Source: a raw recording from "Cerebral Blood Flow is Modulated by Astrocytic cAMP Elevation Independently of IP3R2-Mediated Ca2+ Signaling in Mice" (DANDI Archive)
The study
Astrocytes wrap the brain's blood vessels. The authors ask whether raising astrocyte cAMP changes vessel diameter, and whether this needs calcium release through IP3 receptor type 2. bPAC, a bacterial enzyme that makes cAMP under blue light, was expressed in mouse cortical astrocytes by AAV.

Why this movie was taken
It is one of many recordings, with different pulse lengths and control mice for comparison; it was not chosen for what it shows and may be uneventful. A female C57BL/6j bPAC mouse, 11 weeks, under ketamine-xylazine, gets one 200 ms blue pulse at 18.9-19.1 s; an even flash then is light leaking into the camera. Somatosensory cortex is seen from above by one-photon macroscope (560 nm excitation). Left: fluorescence of astrocytic Pink Flamindo, brighter when cAMP rises; vessels are dark, single cells unresolved. Right: smoothed change from the first 18 s (mid-grey none, white brighter, black dimmer; ±14.3%). The 150 frames, 0.8 s apart, cover 0-119.2 s, each averaging 4 raw frames; this is an excerpt of a longer recording. Scale not recorded; view may be rotated or mirrored. Motion and bleaching are uncorrected; they and blood volume also alter brightness.

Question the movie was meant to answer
Does the astrocyte cAMP signal or the vessels' appearance change after a brief blue pulse and, if so, when and where?

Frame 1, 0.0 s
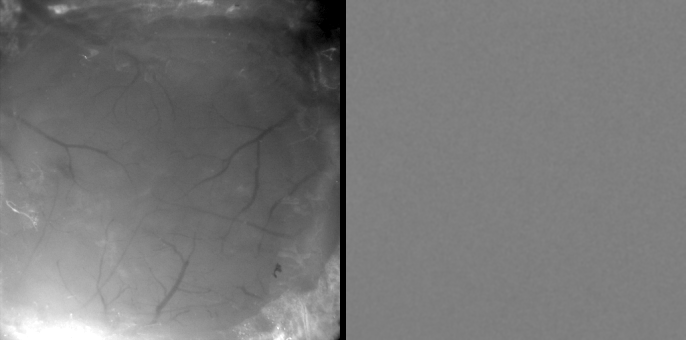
The cortical astrocytes here are in their unstimulated state, about 19 s before the light pulse: the change map is nearly flat, so Pink Flamindo reports no regional departure from the cAMP level averaged over the first 18 s. That baseline is relative, so it does not give the absolute cAMP concentration.

Astrocytes tile the cortex and press endfeet against arterioles, capillaries and venules, where they can influence the smooth muscle and pericytes that set vessel diameter. Their cAMP normally reflects a balance between cyclases, driven for example by noradrenaline acting on beta-adrenergic receptors, and breakdown by phosphodiesterases. bPAC bypasses the receptors, making cAMP directly from ATP under blue light, so the pulse will test whether astrocytic cAMP alone is enough to alter the vessels.

The branching surface vessels appear dark, mainly because haemoglobin absorbs the light and blood carries no sensor. Arteries and veins cannot be told apart with confidence here. The tissue glow pools light from many astrocytes and their fine processes, and its unevenness probably mixes sensor expression, illumination and bright window margins. Because dilating vessels would hold more absorbing blood, later dimming could reflect blood volume as well as falling cAMP.

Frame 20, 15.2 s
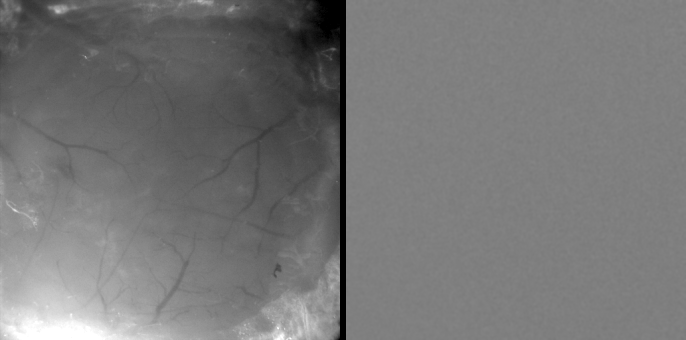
The astrocytes hold a steady baseline through these 15 s, still before the pulse: Pink Flamindo stays within about 0.2% of its reference everywhere, so cAMP production and breakdown appear balanced at this scale. These frames help define the reference, which centres the map near zero, but a sizeable ramp or wave would still show. Small or opposing changes in single astrocytes could cancel out.

The quiet fits the anaesthesia. Xylazine, an alpha2-adrenergic agonist, is known to reduce noradrenaline release, so bursts of beta-receptor-driven cAMP are probably rare. The steadiness also gives no sign that the 560 nm imaging light is progressively activating bPAC, which absorbs mainly blue, although constant dark activity would be invisible here.

The surface vessels keep their course and calibre but are not perfectly quiet. The thickest vessel darkens and lightens against the tissue by about 0.2%, with dips roughly 7 s apart, and branches on both sides of the window partly share this. Such small swings probably reflect spontaneous blood-volume changes, perhaps vasomotion or a slow trace of breathing, and similar swings after the pulse need not be evoked by light.

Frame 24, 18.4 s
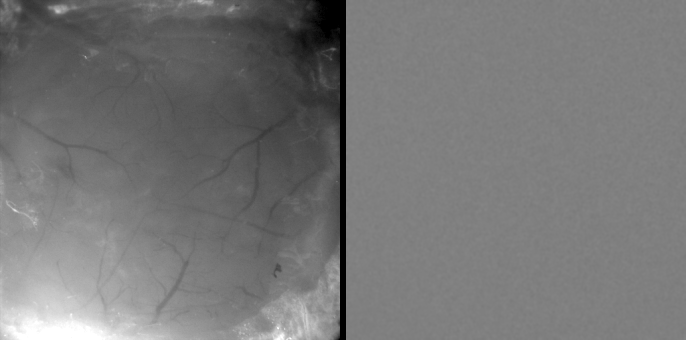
The astrocytes stay at baseline up to the edge of the blue pulse: Pink Flamindo shows no change beyond the flicker between neighbouring frames, and the surface vessels keep their visible course and calibre. Nothing here suggests that a spontaneous cAMP rise or a shift in blood volume is already under way, so a sustained departure from now on could not be put down to a trend visible beforehand.

The label sits within half a second of the pulse, but no even flash appears, so this frame does not yet contain the leaked blue light and bPAC should still be in its dark state. Once lit, the enzyme switches on quickly, but cAMP has to build up against phosphodiesterase breakdown before the sensor reports it. bPAC also goes on working after the light ends: in frog oocytes its activity falls with a time constant of about 10 s [PMC8522238]. Any vessel response would probably come later still.

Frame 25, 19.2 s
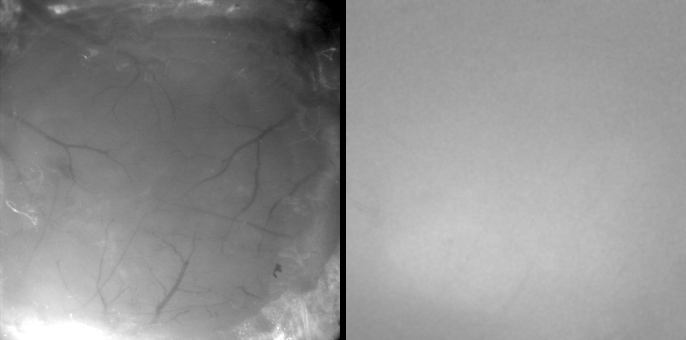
The blue pulse has now probably reached the tissue, and bPAC should be starting to make cAMP from ATP in the astrocytes, but this brightening cannot yet be read as that cAMP. The map rises within one frame by several per cent nearly everywhere, including beyond the exposed cortex, in a smooth gradient that is strongest over one part of the cortex. Leaked pulse light, or fluorescence directly excited by it, would produce such a field-wide step, and the gradient could follow the beam. Early Pink Flamindo signal may be mixed in, since patchy bPAC expression or blue dose could also grade a response.

One surface vessel stands out faintly as brightening less than its surroundings. Blood absorbs blue light and carries no sensor, so this fits either reading and does not show dilation; vessel calibre is unchanged. Persistence will help separate the two: leak should end with the pulse, whereas cAMP should last and may build.

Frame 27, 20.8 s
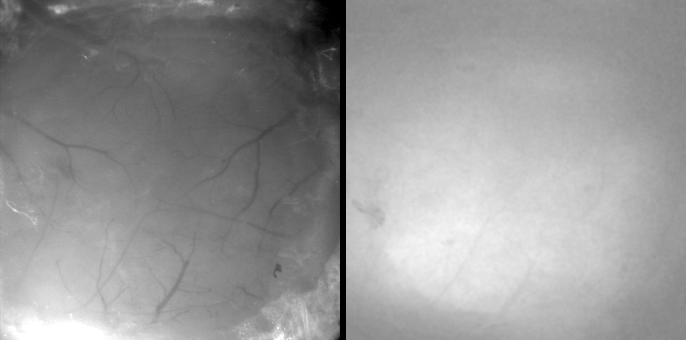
The astrocytes are now most likely accumulating cAMP: Pink Flamindo keeps brightening for more than a second after the blue light ended, reaching about 12% above baseline in the strongest region. Leaked light would have stopped with the pulse. The outer margins show that part clearly, falling back within one frame as the light ends and then rising only a little, so the growing signal belongs mainly to the cortex. A control mouse from the same study, given an equal pulse, showed only the one-frame flash, and blue light alone changes Pink Flamindo little in cultured cells [PMC5544736]. A direct light effect on the sensor is therefore unlikely.

Continued synthesis fits bPAC's slow return to its dark state, with cyclase output outpacing phosphodiesterases. The rise deepens across a broad area together rather than spreading as a front, as expected if many astrocytes are driven at once; its gradient probably reflects blue dose and expression.

Some vessels emerge as thin lines that brighten less than the tissue, which sensor-free blood would do without dilating. No clear change in calibre is visible yet.

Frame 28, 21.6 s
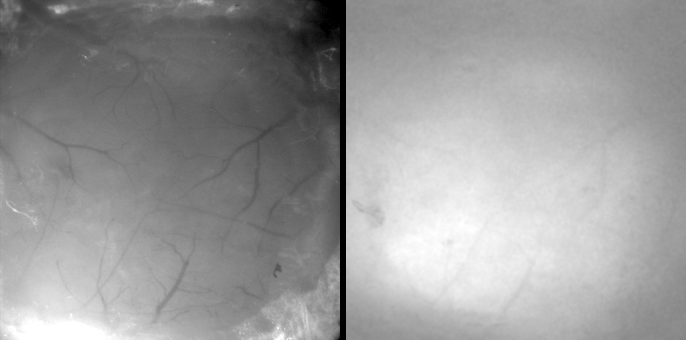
The astrocytes are still gaining cAMP about 2.5 s after the blue light ended: Pink Flamindo brightens further across the same broad region, nearing the top of the map's range in its strongest part, where more growth could be clipped. The surrounding, moderately responding cortex climbs too while the outer margins change little, so the pattern grows in place with no travelling front. bPAC in its lingering active state is probably still outpacing phosphodiesterase breakdown. cAMP passing through astrocytic gap junctions could smooth the edges, but graded blue dose would do the same.

More surface vessels now stand out, including a thicker branch and others toward the side of the window, because they brighten less than the tissue around them. This contrast could grow simply as the sensor signal around blood rises. Early dilation, adding absorbing blood, is possible, but no vessel is visibly wider and these lines do not fall below baseline.

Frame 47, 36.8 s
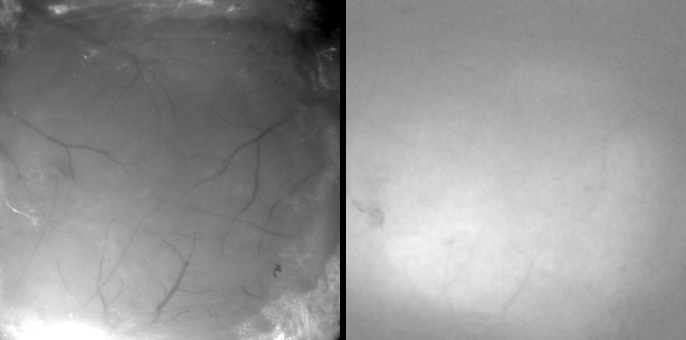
The astrocytes pass their cAMP peak and begin to recover. Pink Flamindo sits on a plateau from about 23 to 27 s and is highest near 26 s, some 7 s after the pulse, at about 15% above baseline in the strongest region, where the change map clips. As bPAC returns to its dark state, phosphodiesterases probably overtake synthesis. The decline is uneven: by 36.8 s the strongest region keeps about four fifths of its peak, while the weakly responding cortex has lost more than half. The signal fades in place, without a travelling front. That could mean faster breakdown or shorter-lived synthesis in the weaker area, with added blood another possibility.

The vessels differ in timing. Branches on both sides of the window, faint in the change map at 21.6 s, stand out by 26-32 s and then weaken, and they are darkest against the tissue at about 28-31 s, when the sensor signal is already past its peak. The extra contrast is only 0.1-0.2%, yet more than the rise in surrounding signal explains, which hints at a small delayed gain in absorbing blood. The tissue does not shift appreciably then. The visible widths of the clearest vessels stay within about 3%, so dilation is not resolved.

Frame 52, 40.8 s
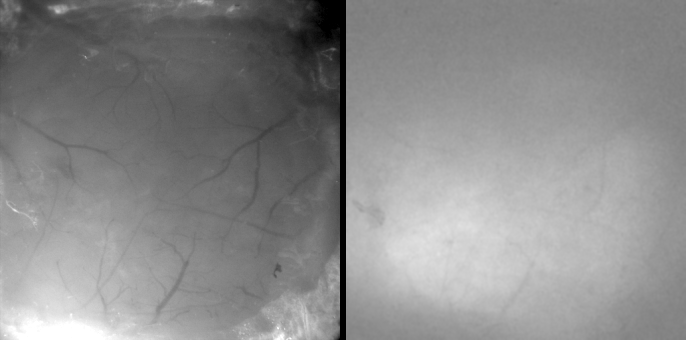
The astrocytes continue to clear cAMP, now about 22 s after the pulse. Pink Flamindo dims across the responding cortex, and the loss quickens to about half a per cent each second in the strongest region, which still stands roughly 10% above baseline. The weakly responding cortex is nearly back to its starting level, so the elevated area seems to shrink toward its core. This is not simply a small response reaching baseline first, because the strongest region keeps about two thirds of its peak and the weak area only about a quarter. A moderately responding patch across the window also keeps about two thirds, so duration follows location as well as amplitude. Regional phosphodiesterase activity, bPAC dose or blood volume could each contribute; cAMP retreating as a front is not needed.

Several surface vessels, including the side branch that had weakened, become slightly clearer in the map at 40.0-40.8 s while the tissue around them dims. Falling sensor signal alone should reduce that contrast, so a brief gain in blood is possible. Its size matches the spontaneous swings present before the pulse, and the vessels show no resolvable change in calibre.

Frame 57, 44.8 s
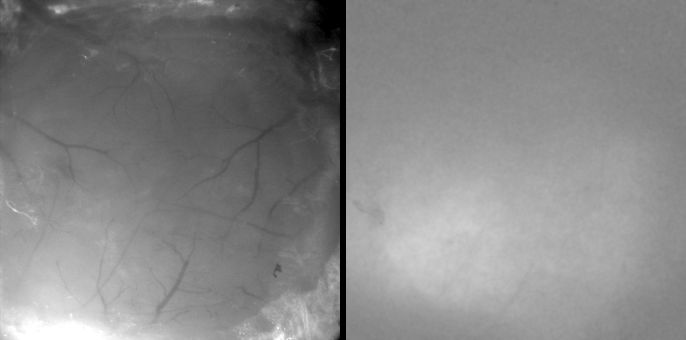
The astrocytes keep returning toward their resting cAMP level, about 26 s after the pulse. Pink Flamindo dims over these 4 s from about 10% to 8% above baseline in the strongest region, while the weakly responding cortex is within 1% of its starting level. The decline is much slower than the rise, which took about 7 s. Phosphodiesterases are probably working against a remnant of active bPAC, so the pace need not reflect their speed alone. Slow release of cAMP from the sensor is unlikely to account for a decline this long, and the loss again occurs in place, without a front.

The side branch and its neighbours lose contrast over the couple of seconds after 40.8 s, and only faint lines remain. They fade faster than the surrounding sensor signal, so a small loss of blood after a brief gain fits better than sensor-free blood alone. The tissue itself hardly moves, which makes sideways movement a poor explanation, although breathing or a slight focus change could add. Swings of this size were already present before the pulse, so they cannot be credited to the cAMP rise, and no vessel visibly changes calibre.

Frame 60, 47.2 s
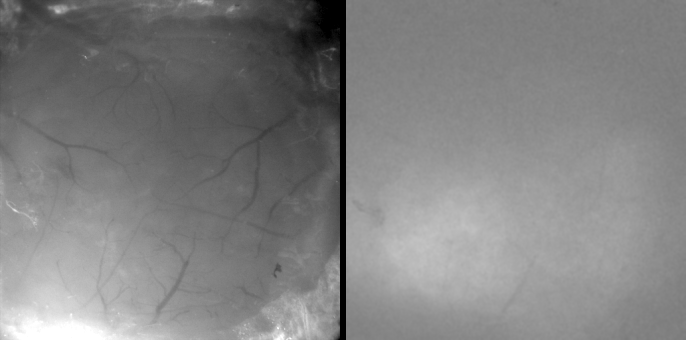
The astrocytes are clearing cAMP at about their fastest visible rate, some 28 s after the pulse. Pink Flamindo loses about 0.6% each second in the strongest region, nearly twice the rate at 33-37 s, and falls there to between 6 and 7% above baseline, while the pattern keeps its place. A decline that steepens is not a simple exponential tail. bPAC activity dying away would leave phosphodiesterases increasingly unopposed, although a sensor close to saturation at the peak or added blood could shape the curve in the same way. Bleaching is far too slow for this.

The thick vessel beside the strongest region gains about a quarter of a per cent in contrast between 44.8 and 46.4 s, becoming a distinct thin line, and a branch across the window shows faintly too. Weakening sensor signal around blood should have the opposite effect, so a small gain in absorbing blood is likely. It comes 6-7 s after the appearance at 40 s, close to the spacing of the swings before the pulse, which favours a spontaneous rhythm, perhaps vasomotion or breathing. The tissue does not jump at this moment and the vessel is not visibly wider.

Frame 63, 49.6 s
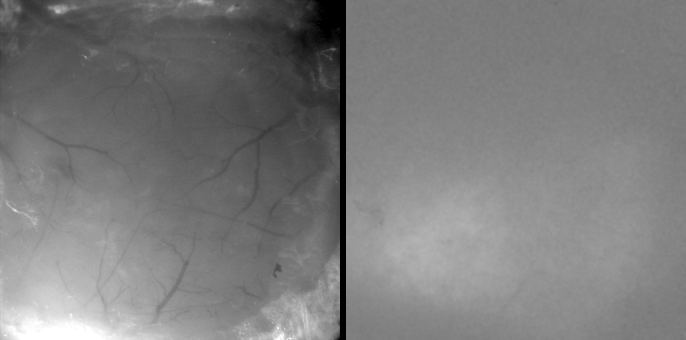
The astrocytes go on losing their extra cAMP quickly, now about 30 s after the pulse: in these 2.4 s Pink Flamindo gives up roughly a quarter of what remained in the strongest region, falling from between 6 and 7% to about 5% above baseline. The weakly responding cortex crosses to slightly below its starting level. The loss is about three times larger in the strongest region than in the weak cortex, so most of it follows the response and fits phosphodiesterases clearing cAMP. The shared part, about half a per cent, is too fast for bleaching alone; late clearance everywhere or a diffuse gain in blood could account for it.

The thick vessel beside the strongest region loses much of the contrast it had at 47.2 s, leaving a faint line, and the branch across the window fades too. Part of this follows the falling sensor signal, and part is probably the end of another small swing in blood volume. The tissue shows no matching shift. No calibre change is visible, so this gives no firm evidence of dilation.

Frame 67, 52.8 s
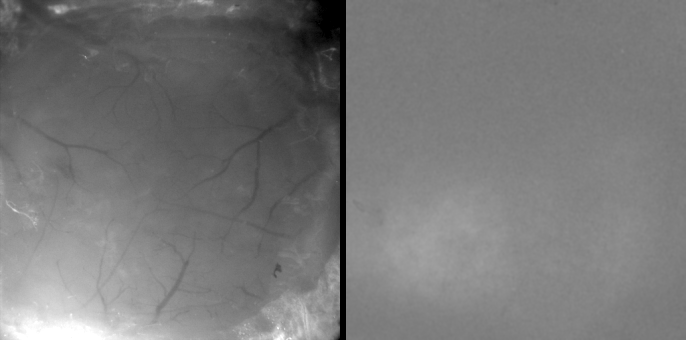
The astrocytes have now lost most of their extra cAMP, about 34 s after the pulse: Pink Flamindo in the strongest region dims to about 3% above baseline, and a weaker patch across the window stays about 1% up. The cortex between them has dropped just below that patch, although it was brighter than the patch at the peak, so the response now looks like two areas. The patch has therefore kept a larger share of its response than the cortex beside it. Uneven bPAC expression, sensor or blue dose alone sets amplitude more readily than duration, so astrocytes there may clear cAMP a little more slowly or keep bPAC active longer; local blood volume could also contribute. Nothing suggests cAMP moving or being made anew.

The least responsive cortex has reached about 0.7% below baseline. Since little stimulated cAMP remains there to lose, bleaching or a little extra blood probably contributes to the dimming elsewhere too, making the true cAMP decay somewhat slower than it appears.

The thick vessel's line has nearly faded from the map by about 52 s. Its visible calibre is unchanged, so no sustained dilation is evident.

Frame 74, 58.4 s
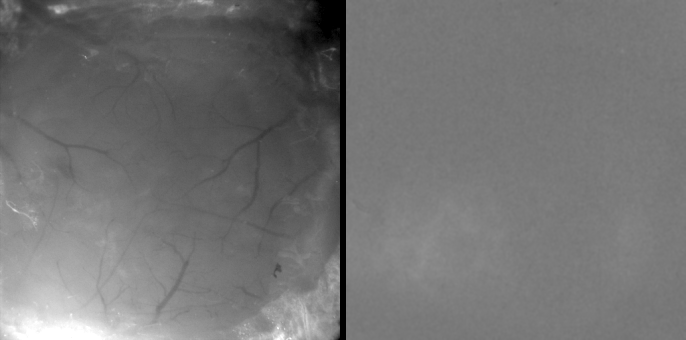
The astrocytes are nearing the end of their cAMP response, about 39 s after the pulse. Pink Flamindo in the strongest region falls to roughly 1% above baseline, and the weaker patch across the window is raised only relative to its neighbours. Phosphodiesterases have probably removed most of the bPAC-made cAMP as the enzyme returned to its dark state, with the remnant in the areas that were slowest to decline. Weakly responding cortex now sits about 1% below baseline. A control mouse given the same pulse had drifted down by about 0.7% at this time, so much of this is probably bleaching or lamp drift, although extra blood or cAMP slightly below rest cannot be excluded.

The thick vessel's line becomes faintly visible again at 53.6-54.4 s, then weakens. With the appearances at about 40 and 47 s, this makes a recurrence every 6-7 s, close to the spacing of the small swings before the pulse. A spontaneous rhythm of blood volume, such as vasomotion, or the trace of breathing fits that better than a response to cAMP. The tissue shows no shift with this timing, and the vessel shows no resolvable widening.

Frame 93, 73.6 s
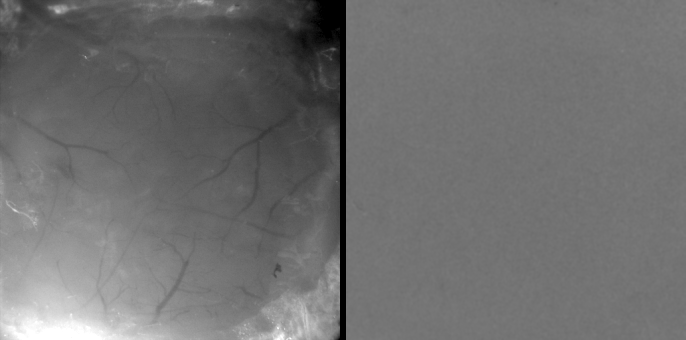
The astrocytes have now lost their detectable cAMP response. Pink Flamindo in the strongest region fades in place, leaves only a faint trace at about 63 s, and merges with the surrounding cortex by about 66-69 s, nearly 50 s after the pulse. Phosphodiesterases have probably cleared the stimulated cAMP, with bPAC largely back in its dark state.

The map then keeps sinking to about 1.4% below its starting level. This late dimming is broad and no longer follows the response pattern, and control mice drift down by a similar amount over the same time, so sensor bleaching or lamp drift explains it more easily than cAMP falling below rest. That drift could hide a small cAMP remnant.

The surface vessels keep their calibre. The thick vessel shows a faint line at about 63-64 s, weaker than before, and then stays close to its starting contrast, so any rhythm is less regular here. A paired dark and light trace beside a bright filament at the window's edge betrays a very slow creep of the tissue, only a few hundredths of a pixel. It grows steadily, so it does not explain vessel lines that come and go within seconds.

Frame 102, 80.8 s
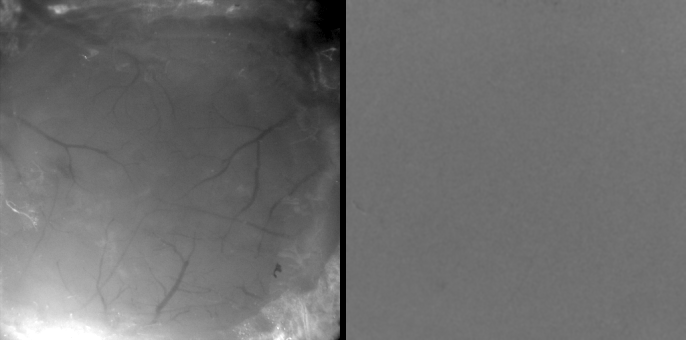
The astrocytes show no renewed cAMP response about a minute after the pulse. Pink Flamindo holds near 1.4-1.5% below its starting level until about 79 s and then dips to about 1.7% at 80.8 s, with the dimming spread across the field rather than following the area that responded. cAMP production and breakdown have therefore probably returned close to balance, with bleaching or lamp drift underneath, as in control mice, and perhaps a small diffuse change in blood. A true undershoot, for example from phosphodiesterases still activated after the cAMP rise, cannot be excluded, but the lack of a matching pattern gives it no support.

The thick vessel beside the formerly strongest region reappears in the map at 76.8-78.4 s, darker than its surroundings by about a third of a per cent, and is gone by 79.2 s. Since little stimulated sensor signal remains around it, this trace is unlikely to be leftover cAMP contrast, and the tissue does not shift with it. A brief gain of blood in that vessel is the likelier reading; one appearance does not by itself show a rhythm. The vessels keep their visible calibre.

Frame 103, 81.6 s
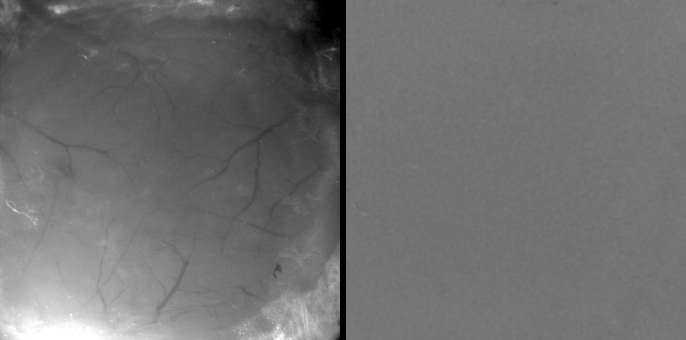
The astrocytes remain near resting cAMP about 62 s after the pulse, with no renewed response. Pink Flamindo brightens by about 0.4% from the previous frame, several times the usual flicker between frames, but this only undoes the dip of the preceding two frames. The rise is almost even over cortex that had responded strongly and weakly, and most of the outer margin shares it. A new burst of cAMP synthesis would more likely be graded like the bPAC response or confined to a patch of cells, so a brief fluctuation in lamp output, or in diffuse blood volume, explains this better.

The tissue still sits about 1.4% below its starting level. That single upward step does not show recovery from an undershoot, nor does it argue against slow bleaching, which such fluctuations can briefly mask. The surface vessels keep their visible calibre and no vessel line emerges clearly in the map, so there is no sign of late dilation or constriction at this resolution.

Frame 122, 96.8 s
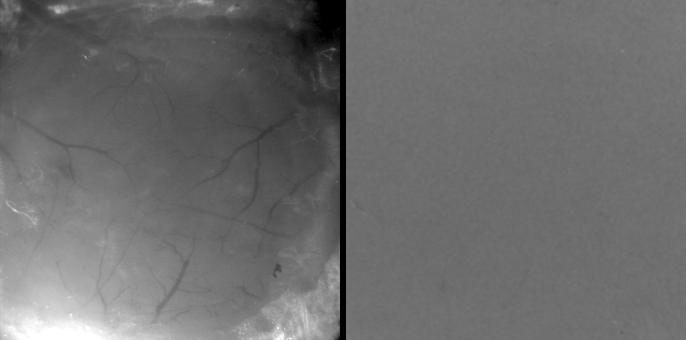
The astrocytes stay near resting cAMP about 78 s after the pulse, with no second response. Pink Flamindo sinks from about 1.4% to 1.9% below its starting level, without a patch that stands out. The loss is perhaps slightly deeper over the exposed cortex than toward one margin. Sensor bleaching or a little extra blood could do this, and lamp drift alone would be more even. Control mice sink by a similar amount, so cAMP held below rest is not needed, although a small undershoot remains possible.

The thick vessel is very faintly visible in the map at about 89-90 s and again at 94.4 and 96.8 s, each time darker than the tissue by only about 0.1-0.2%, within the range of its swings before the pulse. Brief, slight gains in local blood fit this. A fork of a neighbouring vessel shows as a small dark spot through much of the interval, and the paired trace beside the edge filament persists. Both are steady rather than brief, so the tissue's very slow creep could explain the spot. Neither vessel visibly widens or narrows.

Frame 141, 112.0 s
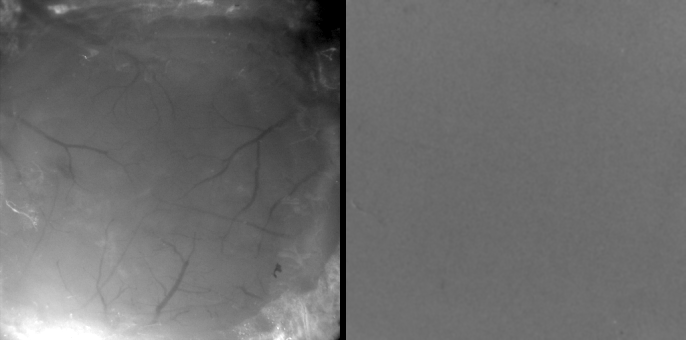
The astrocytes stay close to resting cAMP about 93 s after the pulse, with no second response. Pink Flamindo slides only a fraction of a per cent further, to roughly 2% below its starting level, and this small loss is little more than the flicker between frames. The dimming remains broad, slightly less toward one margin, and does not redraw the area that responded. That still fits sensor bleaching, perhaps with a little extra blood, better than cAMP held below rest, although the sensor alone cannot exclude a small undershoot.

The thick vessel's line stays faint until about 99 s and then is barely visible. A branching vessel on the opposite side of the window becomes a faint dark line at 110.4-112.0 s, about 0.15% darker than the tissue. That is above the noise and follows the vessel's course for several frames, while the tissue does not shift, so a slight, brief gain in blood is probable. It is no larger than the swings before the pulse. The vessels keep their visible calibre, giving no evidence of late dilation or constriction at this resolution.

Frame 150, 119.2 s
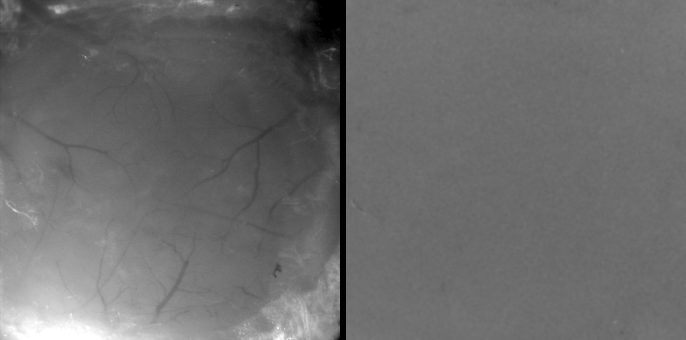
The astrocytes did not visibly change over these last 7 s and remain near resting cAMP, 100 s after the pulse. Pink Flamindo stays roughly 2% below its starting level, as far as control mice also drift, with only frame-to-frame flicker. The faint line of the side branch is gone by about 114 s. In the last two seconds several vessels, most clearly the branch on the other side, turn slightly lighter than before against the tissue, by about 0.2%. Blood volume probably wavers both ways, and the vessels keep their visible calibre.

Within this excerpt, one brief pulse was followed by a single broad rise, highest about 7 s later and fading in place over the next 40 s or so, consistent with transient bPAC synthesis followed by phosphodiesterase breakdown. The weakly responding cortex recovered first. The delayed vessel contrast around 26-32 s remains the best hint of added blood, but it is about as small as the spontaneous swings and no dilation was resolved. A control mouse given the same pulse showed only the flash, so a direct light effect on the sensor is unlikely.

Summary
Astrocytes wrap cortical vessels with endfeet. bPAC lets blue light make cAMP inside them without receptors, while phosphodiesterases break it down. Before the pulse, astrocytic cAMP was steady at this scale, with Pink Flamindo flat through 18.4 s, while the clearest vessels already wavered by about 0.2% against the tissue. At 19.2 s the field stepped up through leaked pulse light mixed with early signal. The cortex kept brightening after the light ended, held a plateau at 23-27 s and was highest near 26 s, about 15% above baseline in its strongest region. This fits lingering bPAC activity outpacing breakdown. The response grew and faded in place, without a travelling front. The fall started slowly, steepened to about 0.6% each second near 45-50 s, and was uneven: weakly responding cortex halved by about 40 s, the strongest region by about 47 s. The response merged with its surroundings by about 66-69 s. The tissue then drifted to roughly 2% below baseline, as in control mice, probably from bleaching or lamp drift. Surface vessels kept their visible calibre.

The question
The movie answers partly. The astrocytic signal clearly changes: it is flat before the pulse, high at 20.8-21.6 s, maximal around 26 s, still 6-7% up at 47.2 s in its strongest region and gone by about 69 s. It is broad and strongest in one region, with a weaker patch across the window. A control mouse given the same pulse showed only a one-frame flash, and blue light alone changes the sensor little in cultured cells [PMC5544736], so timing, persistence and control all point to cAMP. The vessels' appearance changes in the map, as lines from about 20 s, a delayed gain in some branches at 28-31 s and brief traces at about 40, 47 and 54 s. Sensor-free blood explains most of the early contrast. The brief traces match swings seen before the pulse, and tissue movement is too small and too slow to make them. The clearest vessels' visible widths stayed within about 3%, so no dilation or constriction is resolved, and IP3 receptor dependence is untested.

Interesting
First, the rise took about 7 s but the decline about 40 s, and it steepened before it ended. Residual bPAC, whose activity decays with a time constant of about 10 s in oocytes [PMC8522238], may keep making cAMP while phosphodiesterases clear it. A sensor near saturation or added blood could also shape the curve. The asymmetry is certain; its cause is moderately likely. Phosphodiesterase inhibitors, varied pulse lengths and a blood-insensitive reference fluorophore would test this.

Second, duration differed by region. By 52.8 s a patch across the window was brighter than the cortex beside it, reversing their order at the peak, and weakly responding cortex elsewhere recovered several seconds earlier. Amplitude alone does not explain this, so astrocytes might differ in cAMP breakdown or in how long bPAC stays active, or blood volume might differ. Confidence in a cellular difference is low to moderate. Comparing decay rates with post-mortem bPAC and sensor maps, and moving the beam, would separate these.

Third, branches on both sides gained 0.1-0.2% of extra contrast at 28-31 s, just after the sensor peak. This could be a delayed local gain in blood, perhaps dilation driven by endfeet. Confidence is low: the gain is about as small as the spontaneous swings, and two other bPAC mice given the same pulse showed no such lag over their vessels together. Two-photon diameter measurements of labelled plasma, with bPAC-negative controls, would test it.

